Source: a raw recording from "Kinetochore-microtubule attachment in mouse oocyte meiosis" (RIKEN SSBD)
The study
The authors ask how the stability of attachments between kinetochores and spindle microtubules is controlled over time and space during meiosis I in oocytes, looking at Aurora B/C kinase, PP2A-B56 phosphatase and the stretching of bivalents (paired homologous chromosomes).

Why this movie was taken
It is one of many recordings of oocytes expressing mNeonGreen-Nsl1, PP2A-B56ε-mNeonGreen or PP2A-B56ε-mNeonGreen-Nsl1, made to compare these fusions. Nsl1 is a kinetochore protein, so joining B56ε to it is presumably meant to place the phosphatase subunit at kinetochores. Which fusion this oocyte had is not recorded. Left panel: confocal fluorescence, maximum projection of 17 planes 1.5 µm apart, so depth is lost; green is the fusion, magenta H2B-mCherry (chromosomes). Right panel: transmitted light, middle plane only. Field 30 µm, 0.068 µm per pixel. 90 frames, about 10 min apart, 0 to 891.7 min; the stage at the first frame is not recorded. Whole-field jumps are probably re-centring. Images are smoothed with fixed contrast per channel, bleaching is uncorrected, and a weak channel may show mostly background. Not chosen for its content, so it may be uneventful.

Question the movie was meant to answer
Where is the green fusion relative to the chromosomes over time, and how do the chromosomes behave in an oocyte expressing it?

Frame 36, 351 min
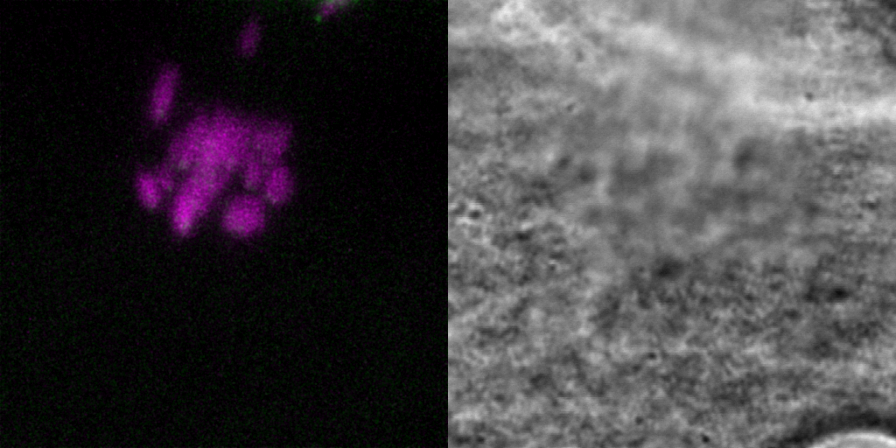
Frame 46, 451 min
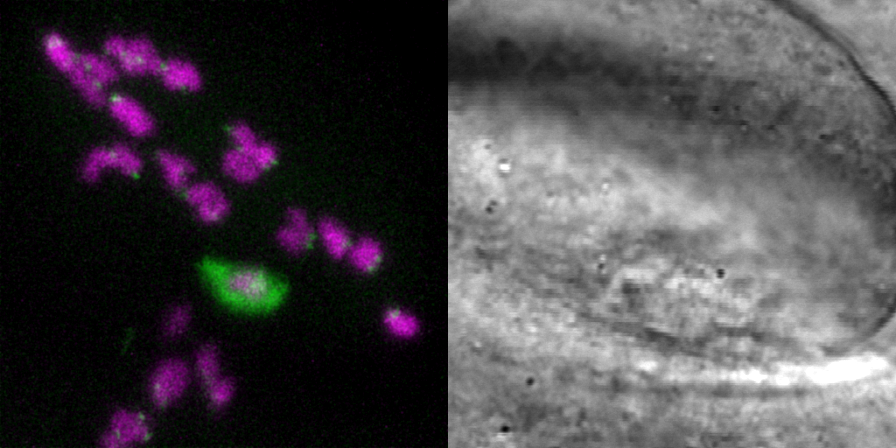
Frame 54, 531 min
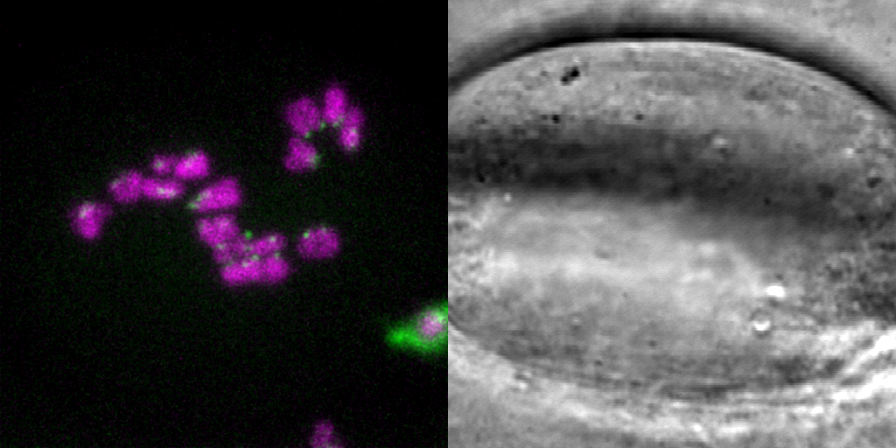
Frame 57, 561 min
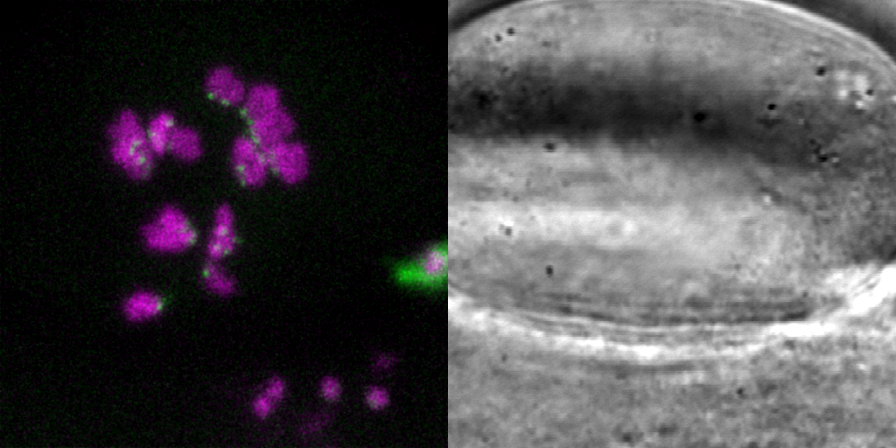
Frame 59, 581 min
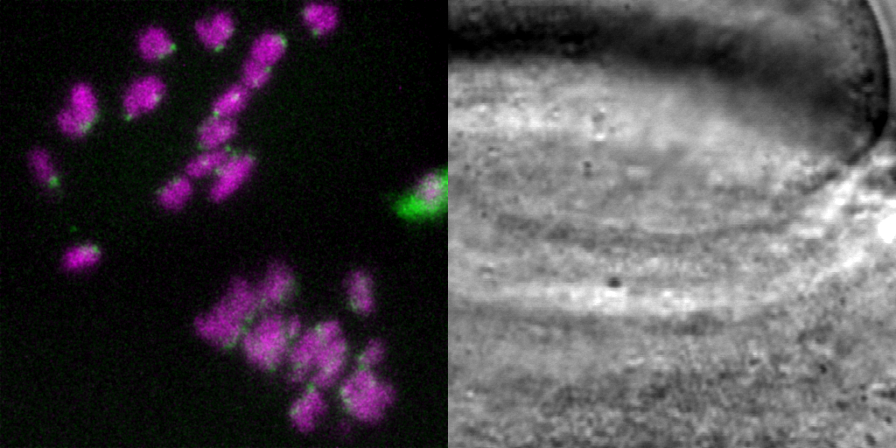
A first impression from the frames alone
The fusion builds a very long-lived midzone or midbody-like body that encloses chromatin. Seen: a patchy band of fusion forms between the sets at 341 min and condenses by 361 min into a body several µm long. It is far brighter than any kinetochore focus and lasts until about 751 min, more than six hours. An H2B core sits inside it. The core is smaller than the body and often off-centre, so simple bleed-through does not explain it well. Known: B56 phosphatase has been linked to the anaphase central spindle in other cells, whereas Nsl1 is chiefly a kinetochore protein. Inference: the B56ε part probably drives this pool, and trapped chromatin may delay abscission and stabilise the remnant. Kinetochore plus midzone signal in one cell hints at the double fusion, but the construct is unrecorded.

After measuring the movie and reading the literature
Oocyte midbody gathers tagged protein, traps some chromatin
In 3 of 4 mouse egg cells examined, a green fusion protein of unrecorded identity forms a bright midbody-like body between the chromosomes separated by the first division; in one of the four the body stays in view for more than six hours with a chromosome-sized piece of chromatin held at it.

What cannot be tested comes first. The construct is unknown in all four movies, only maximum projections exist, and there is no midzone marker, DNA dye or abscission readout.

What is seen holds up. At anaphase I a patchy green band appears between the separating sets at 341 min and is one compact body by 361 min. It stays visible until 741 min, at least 380 min, then disappears within two frames without a matching change in chromosome brightness, so either disassembly or escape from the stack is possible. It saturates the display early and is about twice as bright as contemporary kinetochores late, but at 461-501 min its peak only equals metaphase foci. Its integrated green (4.3-10.6) exceeds that of 38-40 metaphase foci together (2.2-2.9). Transfer from kinetochores was not measured.

H2B strands run into the body and leave a round core. Bleed-through does not explain the core in frames 47-71: correlation is 0.15 and the brightest green pixels have median red 0.068, against 0.92 correlation in other3, where red does copy green. Frames 37-46 are less clean (0.37). The core holds slightly less H2B than isolated objects in the same frames (1.37 against 1.63). One chromosome, or part of one, at the cleavage plane is the best reading; projection cannot prove that it is enclosed.

A bright body occurs in 3 of 4 movies. Other2 shows a sheet across the anaphase spindle becoming a ball and later a ring; other3 shows a hollow body. Visibility beyond six hours and a round chromatin core are each shown in 1 of 4. Other4 has strong kinetochores from before nuclear envelope breakdown and no large body, but has a small bright focus and a faint late band, and its likely formation frame is black. It therefore only weakly suggests that B56ε, not Nsl1, makes the pool.

Two of the first reader's inferences are not supported. Other2's remnant is visible without H2B about 4-5 h after its midzone, so chromatin is not required for persistence; a delay of abscission is untested. The double fusion is not shown, because the rise of kinetochore signal would also fit B56ε alone.

The nearest paper opened, PMC10654508, already describes midzone-to-midbody-to-remnant behaviour in mouse oocytes, and PP2A-B56 is tied to the mitotic central spindle through KIF4A. What remains new is one of these fusions on that structure, plus one trapped-chromatin case. The source paper could not be opened.

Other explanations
1. Aggregate of overexpressed fusion: about 10%. The equatorial band and the repeat in 3 of 4 argue against; no midzone marker excludes it. Expression may exaggerate the pool.
2. Nsl1 moiety drives the pool: about 35%. Other4 argues weakly against, only if it is Nsl1 alone.
3. Red core is bleed-through: under 5% for the core in frames 47-71; not well tested in frames 37-46. It is the likely explanation of other3's red.
4. Core is H2B-mCherry without DNA: about 10%. The strands argue against.
5. Core attached beside or above the body and not inside it: about 30%. Maximum projection cannot separate these. The core is on average 0.2-0.5 µm from the body's centre in most fully visible frames, and sits at one edge in frame 71.
6. Delayed abscission or stabilised remnant: about 15%, untestable.
7. Double fusion: cannot tell. Kinetochore signal near or at off-chromatin level before NEBD, rising to metaphase (main 0.05 to 0.37; other2 0.07 to 0.45), would also fit PP2A-B56ε-mNeonGreen alone.

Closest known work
Nearest: PMC10654508 (passages opened), mouse oocyte meiotic midbody. PRC1 and MKLP1 go from midzone to midbody and remain in remnants between egg and polar body at metaphase II. Same place, sequence and persistence; differs in marker, and the passages read mention no trapped chromosome.
PMC7108865 (passages opened): refers to the KIF4A-PP2A-B56 complex at the anaphase central spindle, citing Bastos, Cundell & Barr 2014, which I did not find. Mitotic and biochemical.
PMC12357305 (passages opened), review: suggests PP2A-B56 is redirected to KIF4A at the central spindle in anaphase. Not oocyte data.
PMC7072534 (passages opened), PP2A-B56 in mouse meiosis I: passages returned cover kinetochores; searching midzone, central spindle and midbody returned nothing.
PMC6398977 (passages opened): B56 isoforms in arrested HeLa cells.
PMC4855533, PMC8699595 (abstracts only): trapped chromatin delays abscission in somatic or mammalian cells; no abscission measured here.
Left as new: a B56ε or Nsl1 fusion on the oocyte midbody, and one case of chromatin held there.

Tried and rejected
The first body-to-kinetochore ratio (2.5-4) mixed two background methods and was replaced. My earlier statement that most green moves from kinetochores to the equator is withdrawn: transfer was never measured. My earlier reading of the loss as equally likely a depth exit is now undecided. A check's threshold jumped to chromosomes in several frames after 61; a check's mask merges with the oocyte set from frame 72; both were discarded there. A check's searches mostly returned haze or cytoplasm; only other2 frames 122, 123, 132 and other4 frame 42's band match a visible object. A check's other2 bleed test is void because chromosomes overlap the body, and its search for the ring in frames 100-106 landed on chromosome-coloured pixels. The visible thread in other2 frame 104 was not measured. The brightness rise in frames 47-71 is unexplained; a change in depth or orientation is possible.

